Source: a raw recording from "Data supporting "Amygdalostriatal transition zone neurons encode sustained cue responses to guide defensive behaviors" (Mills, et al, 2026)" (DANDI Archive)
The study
The authors imaged calcium signals of Drd1a- or Drd2-expressing neurons in the amygdalostriatal transition zone (ASt), between the amygdala and the tail of the striatum, in freely moving mice during a task with a reward tone and a shock tone, with unpaired controls, or during contextual fear conditioning.

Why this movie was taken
It is one recording of many, collected to ask how ASt neurons represent threat and reward cues and how this relates to defensive behaviour; it was not chosen for what it shows. Male Drd2-Cre mouse J932, trained on both tones; imaged trial 1 of 30, a reward-tone trial. One-photon head-mounted Miniscope; indicator not named, brighter when a neuron is active. Left: fluorescence, mostly out-of-focus glow. Right: local change from each pixel's baseline (30th percentile in this clip), smoothed, diffuse background removed; active cells are bright spots, paired light and dark edges are residual motion. Authors' motion-corrected movie, 3 raw frames averaged per frame, about 0.2 s apart, 0 to 27.87 s. Tone starts at 8.7 s (nominally 10 s). Reward delivery not logged; no port entry detected. Bleaching not corrected; scale not recorded; orientation may be rotated or mirrored.

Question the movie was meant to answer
Does the activity of Drd2 neurons change around the reward-predicting tone, in which cells, and for how long?

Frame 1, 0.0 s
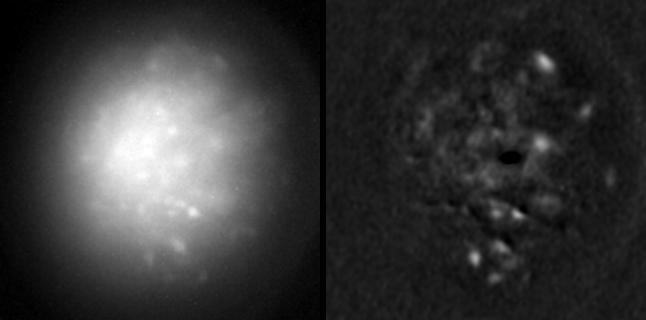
The Drd2 neurons of the amygdalostriatal transition zone are at baseline here, almost 9 s before the tone, and the population is quiet except for a scattered minority of cells. Most are probably spiny projection neurons, like the indirect-pathway neurons of the neighbouring striatum: GABAergic cells held well below threshold by potassium currents, which fire when enough excitatory inputs arrive together. From other work, this region receives auditory and other sensory input from cortex and thalamus, along with amygdala input and dopamine, which acts through Gi-coupled D2 receptors to reduce these cells' excitability. Spiking opens voltage-gated calcium channels, and the indicator reports the calcium rise, which outlasts the spikes.

The experiment asks whether a learned reward tone recruits or suppresses these neurons. Already, a few isolated, cell-sized spots sit above their own baselines, consistent with ongoing spontaneous or movement-related activity. Several in the lower cluster have dark flanks, so residual motion may account for part of their signal. One compact spot lies well below its baseline, perhaps a neuron that is less active now than in much of the clip, though displacement could also do this. None of this activity can be a response to this trial's tone.

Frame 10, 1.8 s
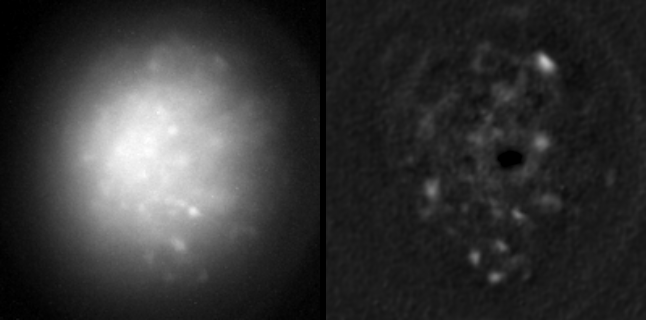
Individual Drd2 neurons are firing in brief, staggered episodes, with no sign of the population acting together, almost 7 s before the tone. A broad oval cell at the margin of the lower cluster, well away from the dark spot, brightens within about 0.5 s and then fades by half over roughly the next second. That is the shape expected of a short spike burst: calcium enters quickly through voltage-gated channels, then pumps and buffers clear it while the indicator unbinds more slowly. The lowest cell of the cluster peaks at the same time, near 0.5 s. As both fade, another neuron on the opposite side of the field switches on at about 1.6 s and is still rising. The neuron beside the dark spot peaks early and declines, while the uppermost bright cell gains signal until about 1.6 s, probably through repeated firing.

The dark flanks in the lower cluster have largely cleared, so motion did contribute there, but one bright spot without such a flank fades smoothly, as calcium clearance would predict. The dark spot persists and widens slightly, which favours a neuron quieter now than for most of the clip over displacement. These uncued transients are the background against which any tone response must be judged.

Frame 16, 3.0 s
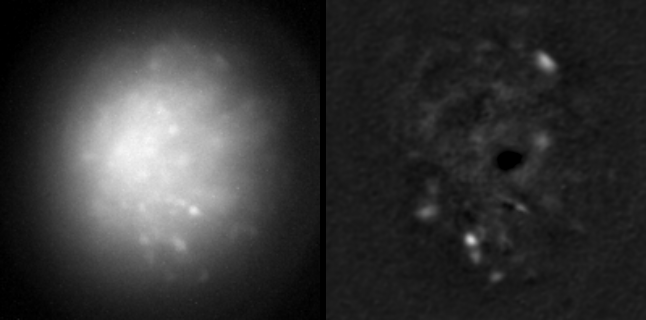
Drd2 neurons keep taking turns, and the active set has changed within about a second, still almost 6 s before the tone. In the lower cluster, a neuron that was silent at 1.8 s appears by 2.4 s and climbs steadily to become one of the brightest cells. A new spot at the matching place in the raw fluorescence supports a real calcium rise. Climbing for over half a second suggests continued spiking, with calcium entering faster than it is cleared, rather than one brief burst.

The neuron that switched on at 1.6 s has already peaked and fades, while its immediate neighbour rises from about 2.0 s and holds. Other cells stay in place, so this is not tissue drift; staggered excitatory inputs could explain it, though the movie cannot show them. The oval cell's calcium is nearly cleared, and the uppermost cell remains active. A paired light-dark streak emerging below the persistent dark spot is probably residual motion.

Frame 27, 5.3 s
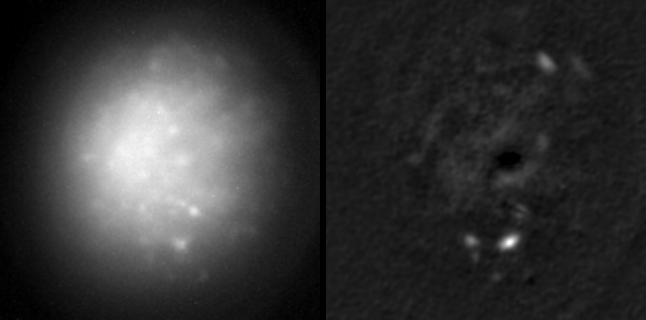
Activity in the lower cluster passes from one Drd2 neuron to its neighbour, still over 3 s before the tone. The cell that was climbing at 3.0 s stops rising by about 3.4 s and fades over the next two seconds, as expected when spiking slows and pumps clear calcium faster than it enters. Beside it, a second neuron is barely detectable at 4.0 s, bright by 4.4 s and the brightest cell from 4.8 s, with a compact raw spot at the same place. The fast rise without a dark partner points to a strong spike burst. The handover could mean staggered inputs; it does not show that one cell drives or inhibits the other.

The neuron on the opposite side has lost its signal, while the uppermost cell dims but persists. A faint spot next to it at 5.3 s may be another cell starting. The streak below the dark spot has mostly cleared, supporting motion. The dark spot itself shrinks because its raw fluorescence steps up at 5.0 s and is already falling by 5.3 s, probably a brief, weak burst in an otherwise quiet neuron. Faint brightening along its lower edge may be a separate source.

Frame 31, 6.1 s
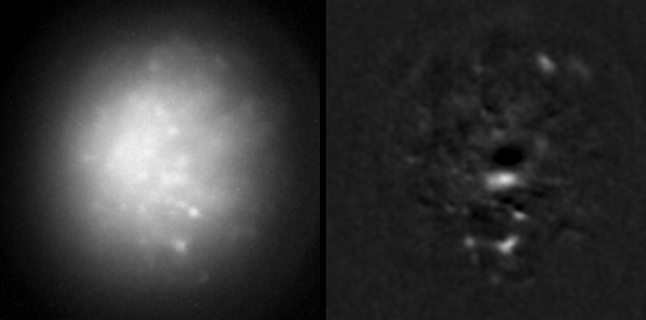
A source just beneath the dark spot becomes active, still more than 2 s before the tone. It is not the oval neuron that fired near 0.6 s, which lies farther off at the margin of the lower cluster and stays quiet. Its signal climbs in every frame from 5.5 s to 6.1 s, with brightening at the same place in the raw fluorescence, as repeated spiking would produce if calcium enters faster than the cell clears it. The outline is too elongated for one compact soma, so two neighbouring neurons may be rising together. The tissue shifts by nearly the whole local displacement range at about 5.9 s, so motion sharpens its edges, but the brightening remains once that shift is allowed for. The dark spot deepens again as its brief rise at 5.0 s passes, perhaps helped by background removal beside a bright source.

The leading neuron of the lower cluster is past its peak and dimming, consistent with its burst ending. Its distorted outline and new light-dark pairs nearby from 5.9 s show that motion contributes, so the sharpening spot between it and the new source is not secure activity. The possible new cell beside the uppermost neuron stays faint.

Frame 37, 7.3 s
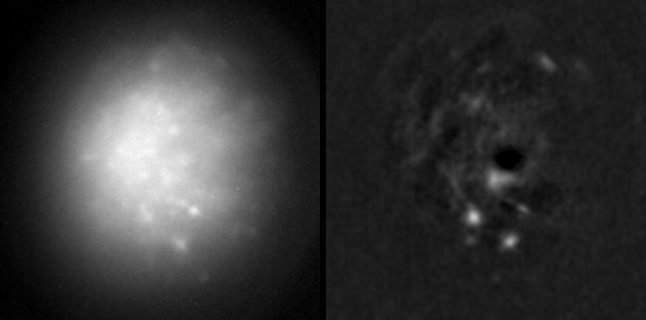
Another Drd2 neuron in the lower cluster starts firing, still more than 1 s before the tone. It is silent at 6.1 s, faintly visible by 6.7 s, and climbs in every frame to become the brightest cell at 7.3 s. A matching raw spot and the lack of a dark partner support a real calcium rise, probably from sustained spiking. Its small neighbour fades meanwhile, so even adjacent cells are not firing together.

The elongated source beneath the dark spot separates into two parts. One, directly beneath the spot, peaks at about 6.3 s and halves in a little over a second. The other, to one side, peaks at about 6.7 s and lasts longer. Different time courses at different places suggest two overlapping neurons with staggered bursts. The dark spot persists as both dim, so background removal beside a bright cell cannot be its main cause.

The forked cell becomes compact as the nearby light-dark pair weakens, confirming that motion had distorted it. Faint curved bands across the field are more likely displaced vessels or tissue edges than recruited neurons.

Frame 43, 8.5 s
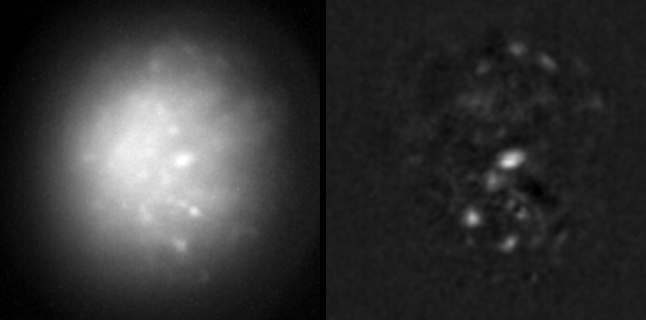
The Drd2 neuron at the persistent dark spot has started firing strongly, just before the tone. Its deficit begins to shrink by about 7.9 s, crosses its baseline near 8.1 s, and by 8.5 s it is the brightest cell, with a bright oval appearing at the same place in the raw fluorescence. A steady climb over more than half a second suggests a sustained spike train, with calcium entering faster than it is cleared. This settles the earlier doubt: the dark spot was a silent neuron, not displacement. Because its baseline sits above that silent level, the cell is probably active for much of the clip.

The rise begins roughly 0.8 s before the logged tone, so the tone cannot have started it; movement or ongoing input could have. Any later elevation in this cell must be judged against this head start.

A second neuron, at the top of the field near the fading uppermost cell, also starts before the tone: it appears from about 8.3 s and already outshines that cell at 8.5 s, with a matching raw spot. The sources beneath the dominant neuron continue to dim and the lower-cluster neurons fade slightly. Light-dark texture around the forked cell still indicates motion.

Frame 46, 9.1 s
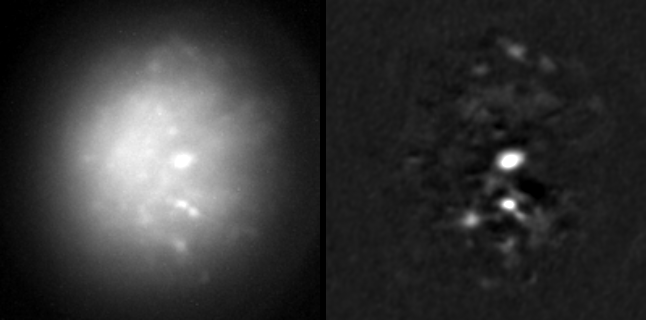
One Drd2 neuron in the lower cluster switches on right at tone onset, making it the first candidate tone response. Its raw fluorescence is flat through 8.5 s, jumps in the 8.7 s frame and peaks by about 9.1 s, with a new compact spot; the faint signal at 8.5 s in the change view is temporal smoothing. This steep rise suggests a strong spike burst, probably driven by converging excitatory input. Auditory input could supply that drive, but each frame averages about 0.2 s, so spiking could have begun just before or just after the tone. With staggered uncued bursts beforehand, one trial cannot separate a response from coincidence.

The previously silent neuron and the top neuron both keep brightening to about 9 s, continuing climbs that began before the tone, so the cue need not explain them. At 9.1 s a faint spot is just emerging next to the top neuron. Most other cells hold or fade, so there is no population-wide recruitment. Streaks sharpen from 8.9 s, suggesting movement; the deepening dark patch between the two brightest cells could be displacement, background removal or reduced activity.

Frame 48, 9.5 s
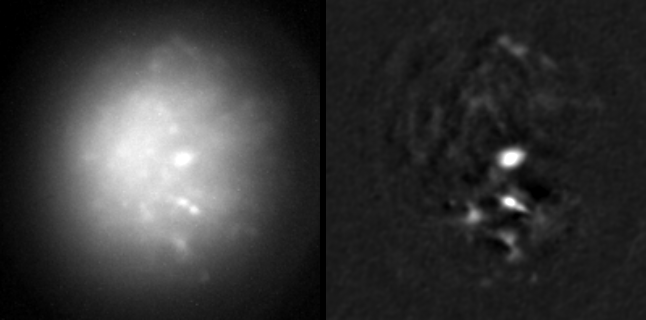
A second candidate tone response appears: a Drd2 neuron at the very top of the field starts rising about 0.4 s after the logged onset. It emerges at 9.1 s beside the top neuron that fired just before the tone, and by 9.5 s the two are distinct spots, one rising as the other fades, with a matching raw rise. This gradual start suggests modest, repeated spiking. A short delay after a cue is plausible for excitatory input reaching threshold, though coincidence remains possible.

The previously silent neuron and the lower-cluster candidate stay bright from 9.1 to 9.5 s, with matching raw spots. Continued spiking could sustain this, as could slow calcium clearance and indicator unbinding.

Tissue movement is strong meanwhile. By 9.5 s lower-field cells have shifted together and curved bands have appeared. The lower candidate's new tail points toward a neighbouring raw spot already visible at 9.1 s and has a dark edge, so it is probably that neighbour displaced rather than newly firing. The forked spot below, with its dark flank, is equally insecure. Overhead tracking averages 37 camera pixels per second around the tone, up from 21 just before, so the mouse was probably moving, but this average straddles the onset and cannot show an orienting response.

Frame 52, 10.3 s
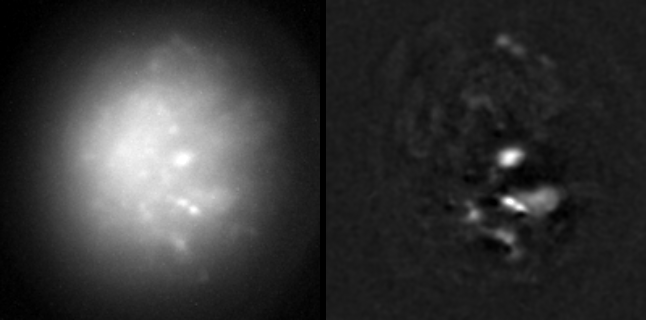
A broad source beside the lower-cluster candidate becomes active about 1.2 s after the logged tone onset. The dark patch there shrinks at 9.7 s, rises above baseline by 9.9 s and keeps brightening to 10.3 s, with matching diffuse brightening in the raw fluorescence, so this looks like real calcium entry. Its place and shape match the broad oval cell that fired near 0.6 s, so it is probably the same neuron in a second episode. The rise from a deficit makes reduced activity the likelier reading of that dark patch.

The delay fits a later cue-related or movement-related input, but this cell's uncued burst shows that a cue is not needed. Meanwhile the neuron at the very top of the field keeps rising and now outshines its fading neighbour, so it is active well beyond 1 s after onset.

The previously silent neuron dims slightly by 10.3 s, probably as its spiking slows. The lower candidate's tail sharpens into a second lobe, but its dark edge persists while the lower field stays displaced, so the neighbour's activity is not established. Recruitment remains confined to a few cells.

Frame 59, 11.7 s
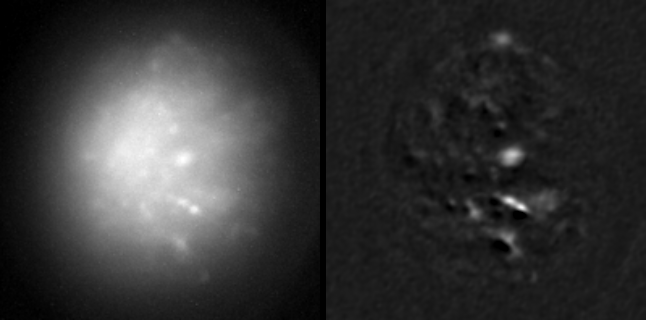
Activity around the tone is diverging: most cells are fading, but the Drd2 neuron at the very top of the field is still brightening 3 s after the logged onset. It has climbed since 9.1 s while its neighbour, active from before the tone, and the original uppermost bright cell both fade to faint marks. A raw spot persists at its place, so this is probably sustained spiking, with calcium entering faster than it is cleared. Its start just after onset makes it the longest-lasting candidate response so far.

The broad source peaks near 10.3 to 10.5 s, then falls to about half by 11.7 s. It resembles the oval cell's uncued episode, so this looks like a short firing episode followed by calcium clearance.

The previously silent neuron fades more gradually and remains well above baseline. Sparser continued spiking could slow its decline, as could slow clearance after a larger calcium load.

The lower-cluster candidate falls smoothly to about half its peak, as expected of one burst being cleared, and its raw spot is now dimmer than its neighbour's. The neighbour's lobe persists, but the dark flank beneath it deepens as light-dark pairs multiply nearby, so displacement is the likelier explanation.

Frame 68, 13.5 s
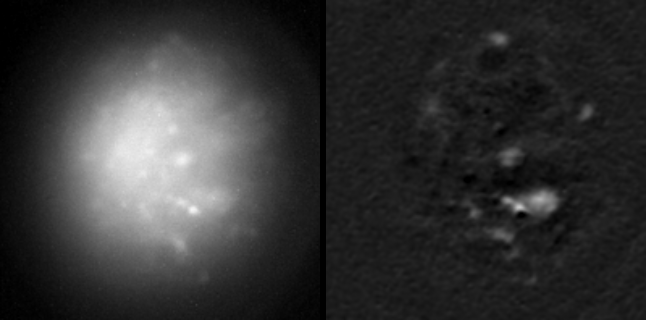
The broad source beside the lower-cluster candidate fires again, almost 5 s after the logged tone onset. Its previous signal has fallen to about 40 per cent of peak by 12.9 s, then begins to rise by 13.3 s and jumps at 13.5 s, with matching diffuse brightening in the raw fluorescence. Calcium is therefore probably entering during a fresh spike burst, stronger than the one that peaked near 10.3 s. This renewed rise favours repeated episodes over one response sustained since the tone.

A second Drd2 neuron, near the edge of the field, is faint at 12.9 s, peaks at 13.3 s and is falling slightly by 13.5 s. It was also bright at the start of the clip, so it too has uncued episodes. Shared input or movement could recruit both cells, but coincidence is enough to explain two.

The neuron at the very top of the field peaks near 12.1 s and declines only slightly by 13.5 s. The previously silent neuron fades steadily, as expected when calcium clearance outpaces entry. The lower candidate's elongated signal and its dark flank shrink together by 13.5 s as light-dark pairs weaken elsewhere, so the tissue is probably settling back, further evidence that displacement produced much of the neighbouring lobe.

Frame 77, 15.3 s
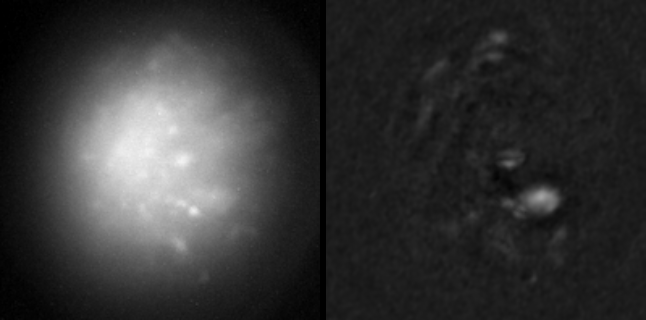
The broad source beside the lower-cluster candidate has its strongest episode so far, more than 5 s after the logged tone onset. It peaks near 13.9 s, then dims and is still the dominant signal at 15.3 s, at a little over half its peak. Its fall keeps much the same pace as after its weaker episode, halving in roughly 2 s, so a larger calcium load cleared at the same rate explains it without continued spiking. The source now has a well-defined oval outline, which favours one large or slightly defocused neuron over several overlapping cells. The dark halo around it is probably background removal, not inhibited neighbours.

The neuron near the edge of the field has lost most of its signal by about 14.9 s, so the two cells' brief overlap did not grow into shared recruitment. The lower candidate's bright lobe and dark flank largely collapse by 14.1 s, confirming that displacement made much of that signal. The previously silent neuron is crossed by a dark line as curved bands return, but its raw spot stops fading at roughly half its rise and holds there to 15.3 s. It has therefore not fallen silent again; low continued firing could hold this level.

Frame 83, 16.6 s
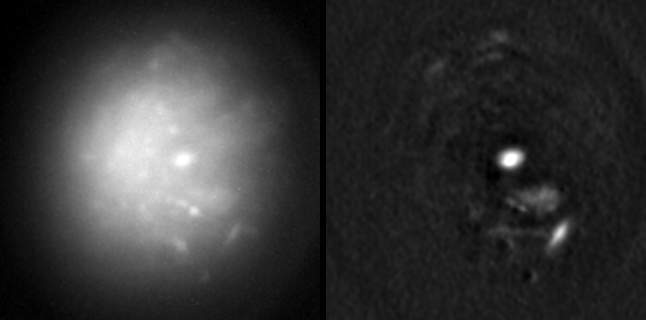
The previously silent Drd2 neuron fires strongly again, about 7.5 s after the logged tone onset. It stays at roughly half its first rise until 16.0 s, then brightens steeply through 16.6 s, beyond its first peak. The dark line across it fills in and the raw spot brightens at the same place, so this is calcium entry, probably from a dense spike burst, rather than displacement. Its first strong episode began before the tone and this one comes long after onset, so neither is locked to cue onset.

An elongated source beyond the broad one starts earlier, rising from about 15.3 s with a matching raw streak. Its spindle shape could be a tilted or elongated soma. The faint line reaching from it toward the lower cluster appears as it brightens and may be a dendrite, though a displaced tissue edge is possible.

The broad source keeps dimming, consistent with calcium clearance outpacing entry. The staggered starts look like turn-taking, not shared recruitment.

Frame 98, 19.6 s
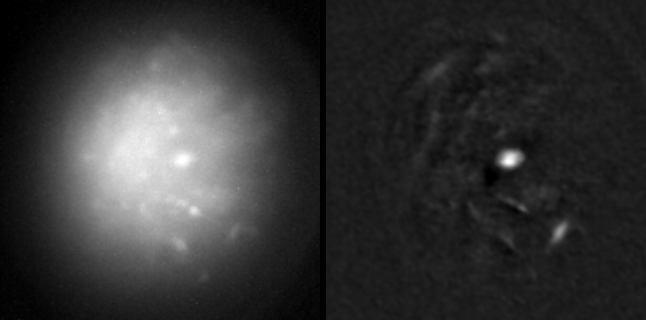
The previously silent Drd2 neuron carries the longest episode of this period, while activity around it winds down and no new cell is convincingly recruited up to 10.9 s after the logged tone onset. Its signal grows until about 17.0 to 17.6 s, then declines gradually, remaining the brightest at 19.6 s. Such a slow fall suggests thinning spiking, though a large calcium load and slow indicator unbinding could also prolong it.

The spindle-shaped neuron peaks by about 17.0 s and fades slowly, and the broad source nearly reaches baseline, so calcium clearance now outpaces entry in both. The faint line beside the spindle is mostly gone by 18.2 s. A thin dendrite could clear calcium faster than its soma, but a displaced edge remains possible.

A dark patch beside the brightest neuron deepens from 18.6 s even as that neuron dims, which argues against background removal alone. It may be a quieter neighbour, but returning curved bands and a light-dark streak at 19.6 s leave motion possible.

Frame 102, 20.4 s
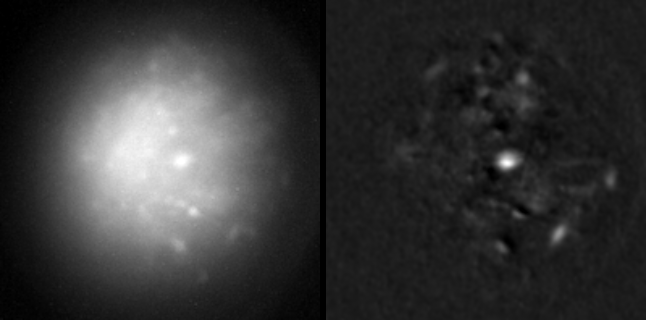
Two Drd2 neurons start together at about 20.2 s, more than 11 s after the logged tone onset and about 1.5 s after the tone's nominal end. One is a compact spot at the top of a mottled group above the dominant cell; the other lies near the field's edge. Both rise within 0.4 s, neither has a dark partner, and the raw fluorescence brightens at both places even when the tissue shift is allowed for. Shared input could start them together, but two cells are few, and no reward delivery is logged that would link them to the outcome.

Much of the other new signal comes from tissue movement. The light-dark streak in the lower cluster nearly vanishes by 20.0 s and returns with its sides reversed by 20.4 s, so the tissue has swung through its usual position and out the other side. Overhead tracking shows the body almost still, so a small head movement is likelier than locomotion. The fainter spots of the mottled group, with dark neighbours, are not secure recruitment.

The dominant neuron is still active and dims only slightly. The dark patch beside it is still deep at 20.0 s, when the streak is almost gone, which favours a quieter neighbour. The spindle-shaped neuron continues its slow decline.

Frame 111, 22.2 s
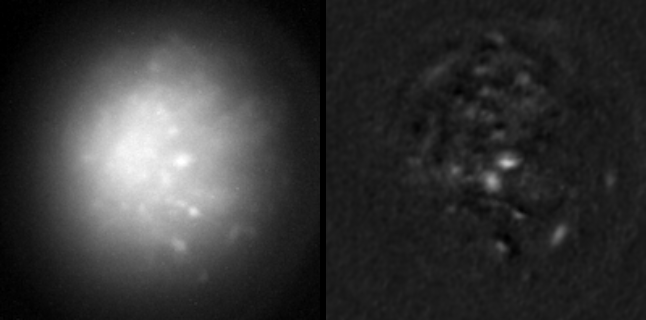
The Drd2 neuron at the dark patch beside the dominant cell starts firing about 12 s after the logged tone onset. The deficit is gone by 20.6 s, a cell-sized spot is clear by 21.4 s, and it brightens to about 22.0 s, with matching raw brightening. Its place matches the later-peaking of the two sources that fired beside the then-silent neuron near 6.7 s, so this is probably a second episode of that cell rather than a new recruit. Having fired before the tone, and now long after it, the cell gives no sign of locking to cue onset.

The dominant neuron dims smoothly as this one rises, as calcium clearance after its burst would produce, though displacement flattens its outline. Its decline began well before the neighbour rose, so the overlap does not show that one cell inhibits the other.

A smaller spot beyond the neighbour climbs from about 21.2 s to 22.2 s and remains once the tissue shift is allowed for, so it is probably a weak burst. The two neurons that started near 20.2 s fade gradually from 20.6 s, as expected of calcium being cleared, and the rest of the mottled group persists without growing into recruitment.

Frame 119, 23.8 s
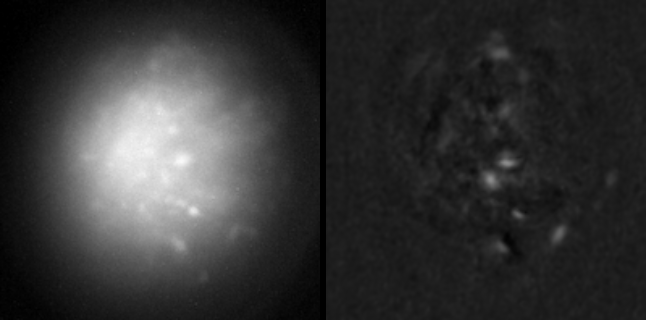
The Drd2 neuron that started firing about 12 s after the logged tone onset stays active, dimming only slightly through 23.8 s, about 15 s after onset. More than 2 s near its peak suggests continued spiking, with calcium entry almost matching clearance, though slow indicator unbinding could prolong the signal. Its dominant neighbour dims further, probably as its spiking thins. The two cells overlap rather than alternate, so there is no sign that one silences the other; displacement flattens the dominant cell's outline.

The mottled group above loses most of its spots together between 23.2 and 23.6 s, as curved bands change, so displacement explains most of it better than recruitment. Its compact upper spot has been fading since 20.6 s, as a real burst would. The small spot beyond the newer neuron is gone by 22.8 s, fitting a brief, weak burst. At the top of the field, a faint patch strengthens from about 22.6 s and becomes compact by 23.6 s, with a slight rise in the raw fluorescence, so another neuron is probably starting to fire.

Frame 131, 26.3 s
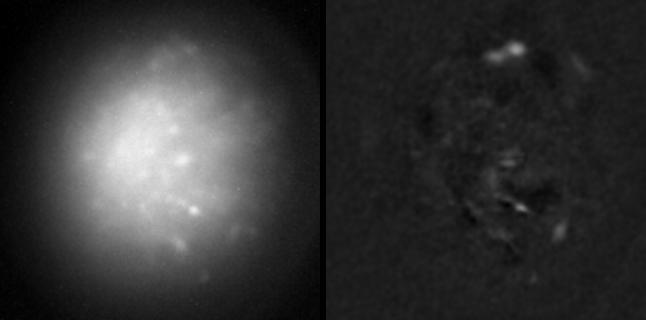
Two adjacent Drd2 neurons at the top of the field are firing in a staggered pair, about 16 s after the logged tone onset. The patch that was strengthening at 23.8 s keeps rising to about 25.2 s. A second spot appears beside it by 24.8 s, is the brighter of the two by 25.4 s and remains bright at 26.3 s. This second cell occupies the place of the top neuron that fired just before the tone at 8.3 to 8.9 s, so it is probably a repeat episode, stronger than the first. A spot in the raw fluorescence and survival of both signals as the curved bands fade support real calcium entry, probably from sustained spiking. Shared input could recruit neighbours like this, but so late an episode does not suggest a cue-onset response.

The neuron that started about 12 s after the tone dims steadily through 25.9 s, as expected when calcium clearance outpaces entry. Its sharper drop by 26.3 s coincides with the dominant neighbour splitting into faint bars and the lowest light-dark pair vanishing, so a tissue shift exaggerates both declines. The dark area beside the lower cluster may include a quieter broad source, but motion remains possible.

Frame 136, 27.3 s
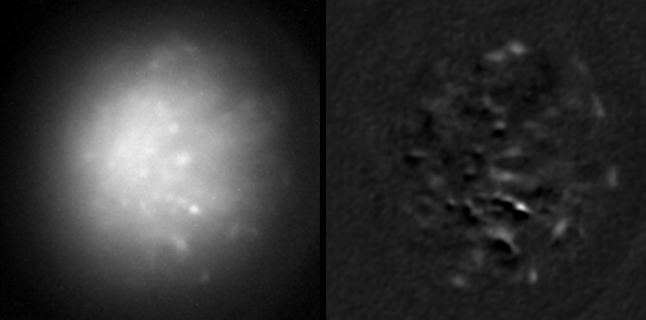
Tissue movement dominates as the recording nears its end, while two Drd2 cells at the field's edges may be starting to fire, more than 18 s after the logged tone onset. Light-dark pairs spread through the lower cluster by 26.5 s and strengthen by 26.7 s, with most dark sides facing the same way. That indicates a shared shift rather than neighbours switching on and off together. Overhead tracking shows the body almost still, so a small head movement is a likelier cause than locomotion. The broad dark area beside the lower cluster breaks up during this shift, weakening the case for a quieter source there.

The neuron near the side edge that fired at 20.2 s brightens again by 27.3 s without a dark partner. A compact spot at the lower edge is only beginning to rise.

A smear below the dominant neuron peaks around 26.9 s, where the first part of the 6 s source lay. It remains when the shift is allowed for, so that cell may be firing again, but the shift is large enough to leave this uncertain. The staggered pair at the top dims gradually, consistent with calcium clearance outpacing entry. This single trial shows mostly staggered local episodes, with no clear population response to the tone.

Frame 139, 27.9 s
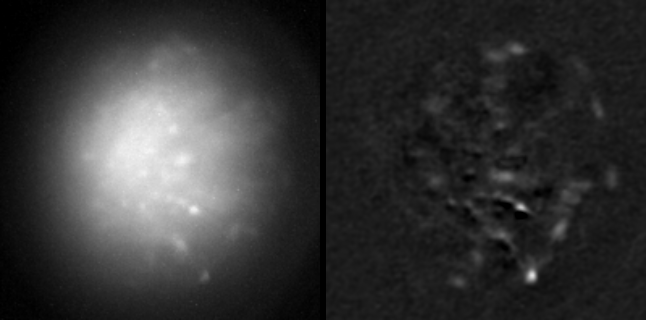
A compact Drd2 neuron at the lower edge of the field starts firing as the recording ends, about 19 s after the logged tone onset. It is faint at 27.3 s, brightens in every frame and is the brightest cell or nearly so by 27.9 s. Its raw spot brightens too and it has no dark partner, so calcium is probably entering through sustained spiking. Faint lines diverge from it as it brightens and could be proximal dendrites sharing the calcium rise, although displaced tissue edges are possible.

A patchy band farther along that edge also strengthens from 27.5 s, but without a distinct raw counterpart it is not secure recruitment. The light-dark pairs in the lower cluster weaken together, so the tissue is settling back. The new cell gains signal meanwhile, which argues against displacement. So late an onset fits the staggered, uncued firing seen before the tone.

